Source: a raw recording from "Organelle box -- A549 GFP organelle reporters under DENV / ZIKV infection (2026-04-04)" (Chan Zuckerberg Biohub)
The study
Live A549 human lung adenocarcinoma cells, each well carrying one GFP-tagged organelle marker, were imaged in 3D every 6 h on a spinning-disk confocal under three conditions: uninfected, Dengue virus and Zika virus. For this marker there is one well per condition, with nine fields each; fields of one well may overlap and are not independent replicates.

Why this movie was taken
It is one field of the Zika virus well (D3) in a systematic collection, not chosen for what it shows; it may be uneventful. Left panel: GFP-tagged EDC4, a P-body marker, as a maximum projection that may not span the whole cell depth, shown with gamma 0.7 and fixed contrast; the brightest parts can saturate. Right panel: label-free phase of the same field, one plane. No channel reports which cells are infected. Scale 0.352 µm per pixel. Only five frames, at 0, 6, 12, 18 and 24 h after the first; filming began a few hours after virus addition, exact delay and dose not given. Cells can move, divide or detach unseen between frames. Bleaching, drift and focus are uncorrected.

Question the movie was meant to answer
Do the distribution and brightness of the EDC4 reporter, and the shape and number of the cells, change over 24 h in a Zika-exposed well, and if so when and in which cells?

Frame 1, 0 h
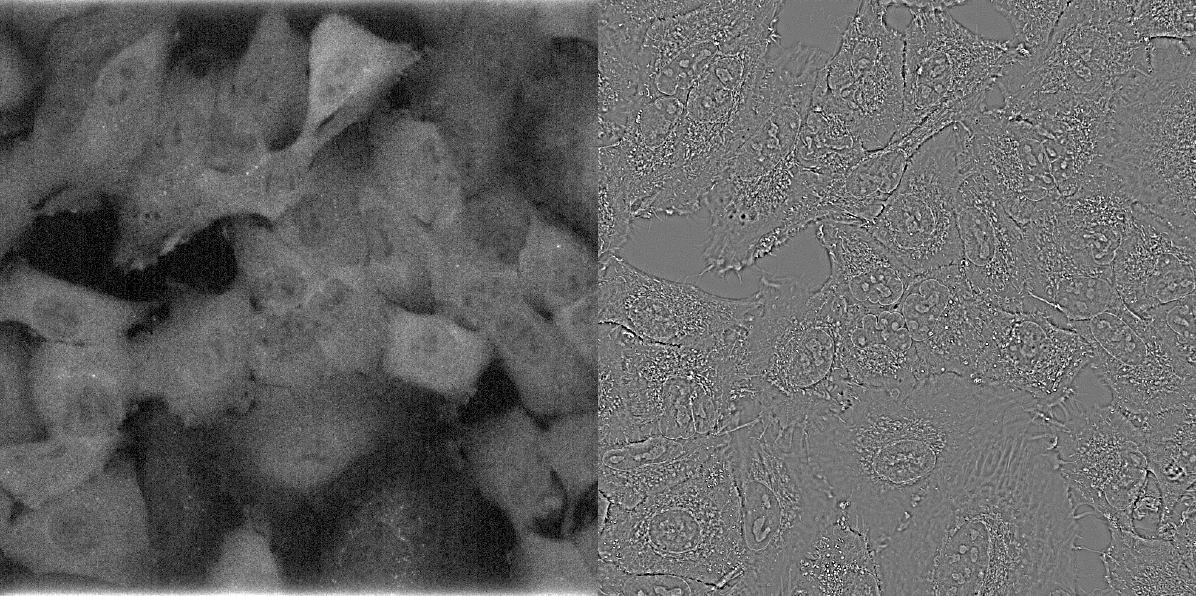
These A549 lung epithelial cells carry GFP on EDC4, a scaffold that brings the decapping enzyme DCP2 together with its activator DCP1. Decapping exposes mRNA to the 5′-3′ exonuclease XRN1, and much of this machinery condenses with silenced mRNA into P-bodies, droplets that exchange protein with the cytosol. Zika's RNA genome is translated and copied in the cytoplasm on remodelled ER. In other work, flavivirus RNA stalls XRN1, leaving a stable fragment, and infection can disperse P-bodies or recruit their proteins. The experiment asks whether EDC4 or the cells change over 24 h of exposure.

At this point, a few hours after virus addition, the cells form a healthy-looking, nearly confluent sheet. They are spread and attached, with intact nuclei, distinct nucleoli and granular perinuclear cytoplasm in phase, and only a few gaps remain. Most EDC4 signal is diffuse in the cytoplasm and weaker over many nuclei; some may be autofluorescence. Only sparse, small puncta stand out, including a short cluster beside one nucleus in the close-up, probably P-bodies. Cells differ in brightness: compact ones are brighter and the very large, flat ones dimmer, which may reflect thickness as much as expression. Nothing yet distinguishes infected cells, and this is not a pre-infection baseline.

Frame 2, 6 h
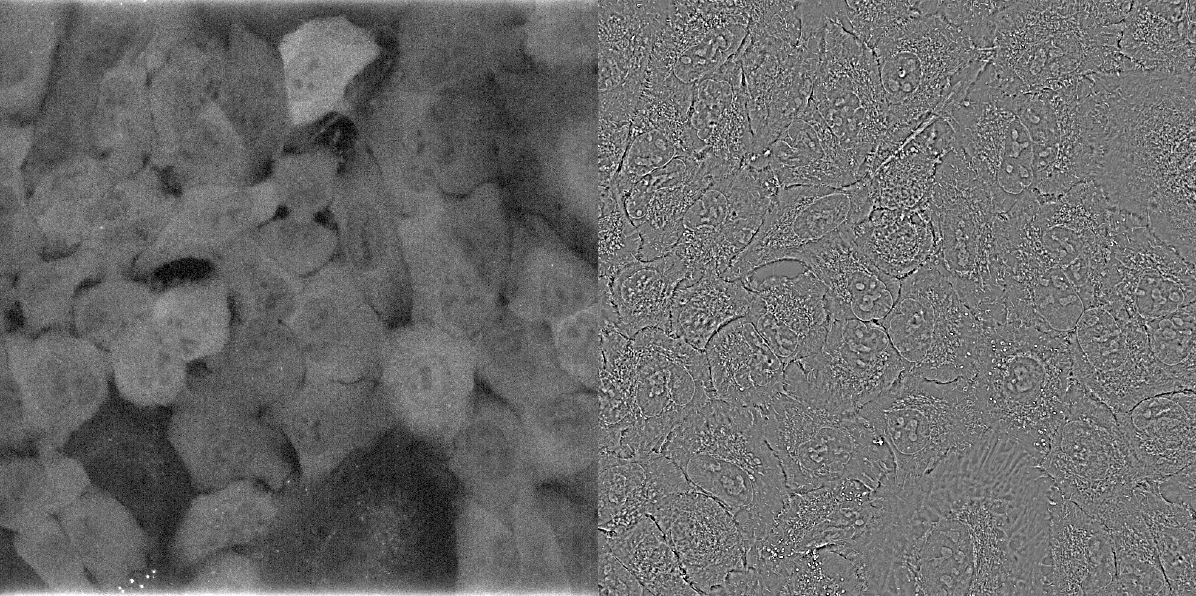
The sheet is still growing and closing rather than failing: cells have spread or moved into the large gap, leaving a small slit, and more, smaller cells now pack the field. Beside the slit, two compact, rounded cells with brighter EDC4 signal touch each other. They could be sisters that have not fully flattened, but both already have interphase nuclei with nucleoli, so any division was over before this frame, and migration could equally have brought them together. Their brightness may simply reflect thickness, as may that of the bright cell near the upper edge, which has drawn in its tapered end.

EDC4 remains mostly diffuse, with no sheet-wide assembly or loss of puncta. A few cells near the lower edge show brighter spots, some in areas with coarse bright granules in phase, so they could be P-bodies or autofluorescent vesicles. Nuclei and nucleoli look intact. Zika may be replicating without visible damage, or few cells may be infected; this field cannot tell.

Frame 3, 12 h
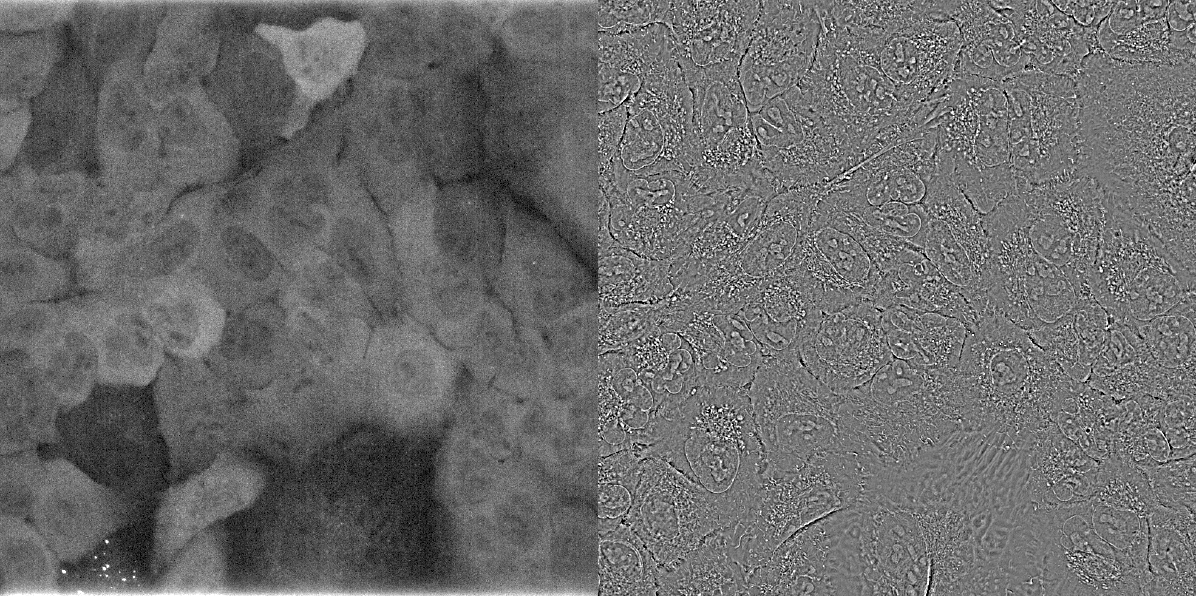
The epithelium is still closing and rearranging: neighbours have covered the slit and most small gaps, while nuclei and nucleoli stay intact. The compact pair remains in contact, both cells still with the interphase nuclei and nucleoli seen at 6 h, which fits sisters without proving it. Both are still roughly 1.3–1.4 times as bright as the typical cell area 6 h later, so higher reporter expression becomes more likely as a contributor beside thickness. The brightest upper cell has become angular, smaller in outline and slightly brighter, and regrown a tapered process, and the bright cell bordering the large flat one has narrowed, so both are probably repositioning.

EDC4 stays mainly cytoplasmic. More nuclei stand out as dim areas, perhaps from flattening or focus rather than export. The faint puncta that the narrowed cell and the large flat cell showed earlier are no longer distinct, which a small focus change could also explain, while the lower-edge cluster shows more very bright spots within or beside a dim cell. These may be P-bodies, autofluorescent vesicles or debris. This local change gives no evidence of a sheet-wide P-body response or viral cell killing.

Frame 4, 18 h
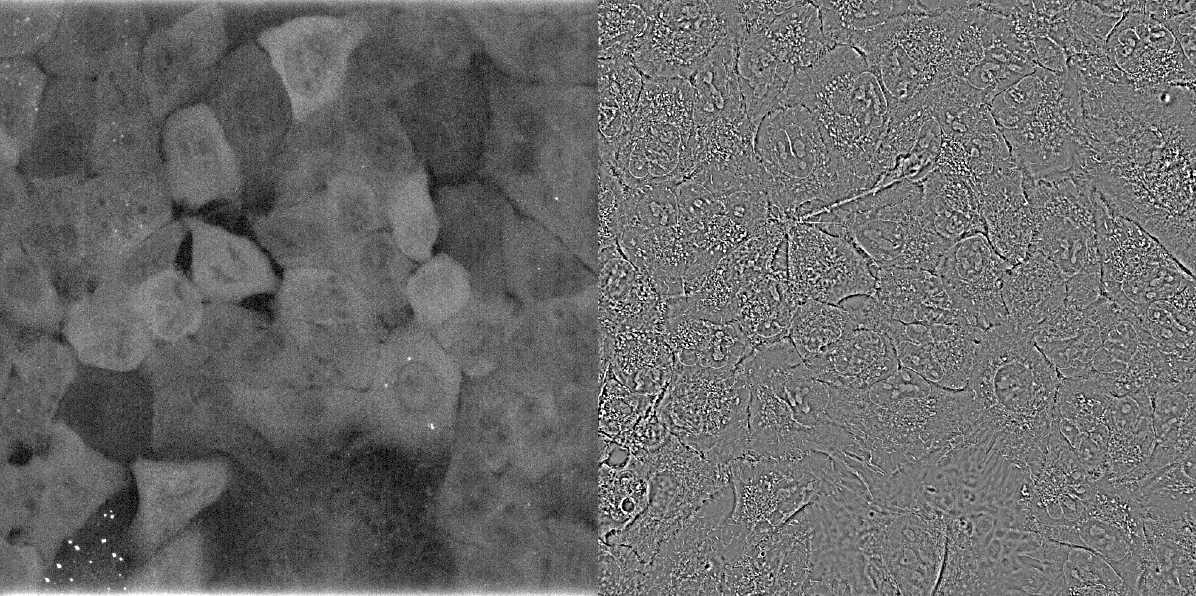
The epithelium is now pulling apart in places as well as rearranging, and new EDC4 puncta have appeared in a few cells. Beside the compact pair, a triangular cell is bordered by new narrow spaces without EDC4 signal, so neighbours have retracted or thinned there. Several other cells have become compact and brighter, including two close together near mid-field; crowding, division or early stress could each explain this. The brightest upper cell has instead spread by nearly a fifth and dimmed with little change in its total signal, which supports thickness as part of its earlier brightness.

At one edge, a cell contains round, phase-clear structures, and one matches a hole in the EDC4 signal, so it is probably a fluid-filled vacuole. Zika causes ER-derived vacuoles in fibroblasts, astrocytes and HeLa cells [PMC7697661], but one cell here cannot establish infection.

Most EDC4 stays diffuse, but groups of small puncta are newly distinct in several neighbouring cells on the side of the sheet nearest the vacuolated cell, some over coarse cytoplasmic granules, and three isolated spots surround the nucleus of the bright cell bordering the large flat one. They could be P-bodies forming in a few stressed cells or autofluorescent vesicles. The lower-edge spots persist in a dim cell. An uninfected field of this experiment also contains such a dim, spotted cell, so that pattern does not need virus. Most nuclei still look intact.

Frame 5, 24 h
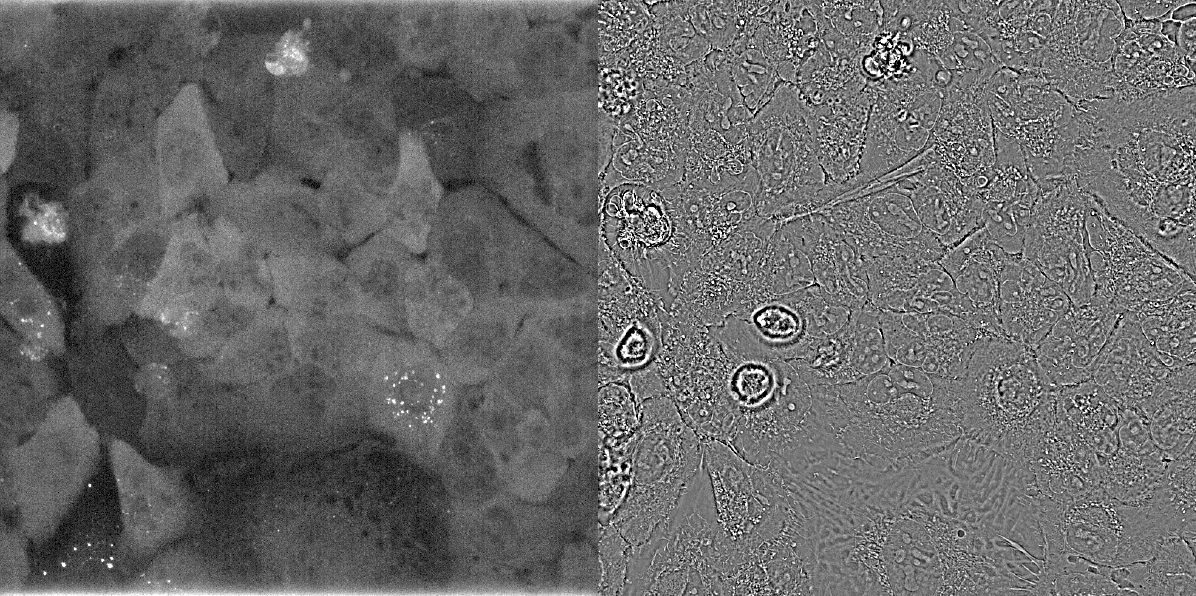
Some cells are now dying while most of the sheet survives. Two bodies, one near the upper edge and one beside a new EDC4-free space at the left margin, are shrunken, lumpy and bright, with coarse fragments in phase, as in apoptosis. The upper one lies where the brightest upper cell was, so it may be that cell's remains. Three refractile round bodies, about 12–16 µm across, are probably detached or dying cells. Their positions are somewhat brighter in EDC4 than the surroundings and each carries new puncta, which could be condensates or autofluorescent debris in them or in the cells beneath. The edge region that was vacuolated is still packed with coarse vesicles.

The strongest reporter change is in a still-spread cell right of centre: its three spots have become more than 30 ringing its nucleus. This could be P-body assembly under stress, but its diffuse EDC4 has hardly fallen, and perinuclear lysosomes would look similar. The nucleus keeps its outline but has turned coarsely granular, with nucleoli hard to make out, so the cell may already be damaged. Fine puncta have also appeared in a spread cell at the left margin and in the narrowed cell, now triangular, near the lower edge.

Elsewhere EDC4 stays diffuse. The gaps beside the triangular cell of the pair's neighbourhood have largely closed, so that retraction was local and reversible. The late onset fits Zika damage, since infected A549 layers in other work begin to lose barrier impedance at about 24 h [PMC9431523], but crowding or imaging stress could contribute.

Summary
EDC4 helps assemble the mRNA-decapping machinery, which exchanges between the cytosol and P-bodies, so its reporter can show stress or viral effects on RNA turnover. In this Zika-exposed A549 sheet, EDC4 was mostly diffuse throughout, with sparse puncta. From 0 to 12 h the cells covered the open gaps and packed more densely, with intact nuclei and nucleoli; growth and migration probably both contributed. Lower-edge spots became prominent at 6–12 h and persisted to 24 h in the area of a dim cell. At 18 h, gaps opened around a triangular cell, several cells were compact and brighter, one edge cell looked vacuolated, and groups of small puncta appeared in several cells on that side. By 24 h those gaps had largely closed, but two cells had become shrunken, fragmented bodies, as in apoptosis, and three refractile round bodies had appeared. One spread cell had gone from three spots at 18 h to more than 30 around a nucleus that had turned granular, and a few others gained fine puncta. Most of the sheet survived.

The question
The movie answers this partly. Cell shape and packing changed throughout, but exact numbers are uncertain because cells crossed the field edges between frames. EDC4 distribution showed no sheet-wide change. The clear changes were in single cells or small groups: lower-edge spots from 6–12 h, new puncta in several cells at 18 h, and perinuclear puncta and bright dying bodies at 24 h. The brightest upper cell dimmed as it spread while its total signal held, so brightness partly follows thickness; bleaching and saturation also prevent a firm reading of expression. In two uninfected fields that stayed in focus, gaps also closed and cells packed, and dim cells with bright puncta were present from the start, some ringing the nucleus at 18 h in one field. Those features therefore need no virus. Neither uninfected field showed the late rise in coarse, dying-looking bodies seen here and in a second field of the Zika well, and more weakly in a Dengue field. That fits viral damage, and in other work infected A549 layers begin to lose impedance about 24 h after infection [PMC9431523]. But there is one well per condition, the uninfected fields began sparser, and nothing marks infected cells, so neither death nor puncta can be attributed to Zika in any given cell.

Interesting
1. The cell right of centre gained its perinuclear puncta while still spread, and its nucleus turned granular in the same 6 h. It may be assembling P-bodies under stress, or accumulating lysosomes as it begins to die. Its diffuse EDC4 hardly fell, so depletion of the cytosolic pool is not evident. The change is clear; its identity and order relative to the nuclear change are not. Staining for DCP1A, a lysosomal marker and viral RNA, with an untagged control for autofluorescence, would separate these.

2. The compact pair, touching from 6 to 18 h, is no longer recognisable at 24 h, and two refractile bodies lie near its former position. The pair may have died together, perhaps as sisters sharing infection or stress. But a bright, spread area also lies there, so the cells may have flattened while unrelated floating cells settled on them. My confidence is low. Imaging every 10–20 min with death and viral reporters would test it.

3. The very large, flat cells persisted while smaller cells died. They may be polyploid or senescent and perhaps more resistant to damage. Their persistence is fairly clear; resistance is a guess from few cells. DNA content, senescence staining and per-cell infection and survival would test it.

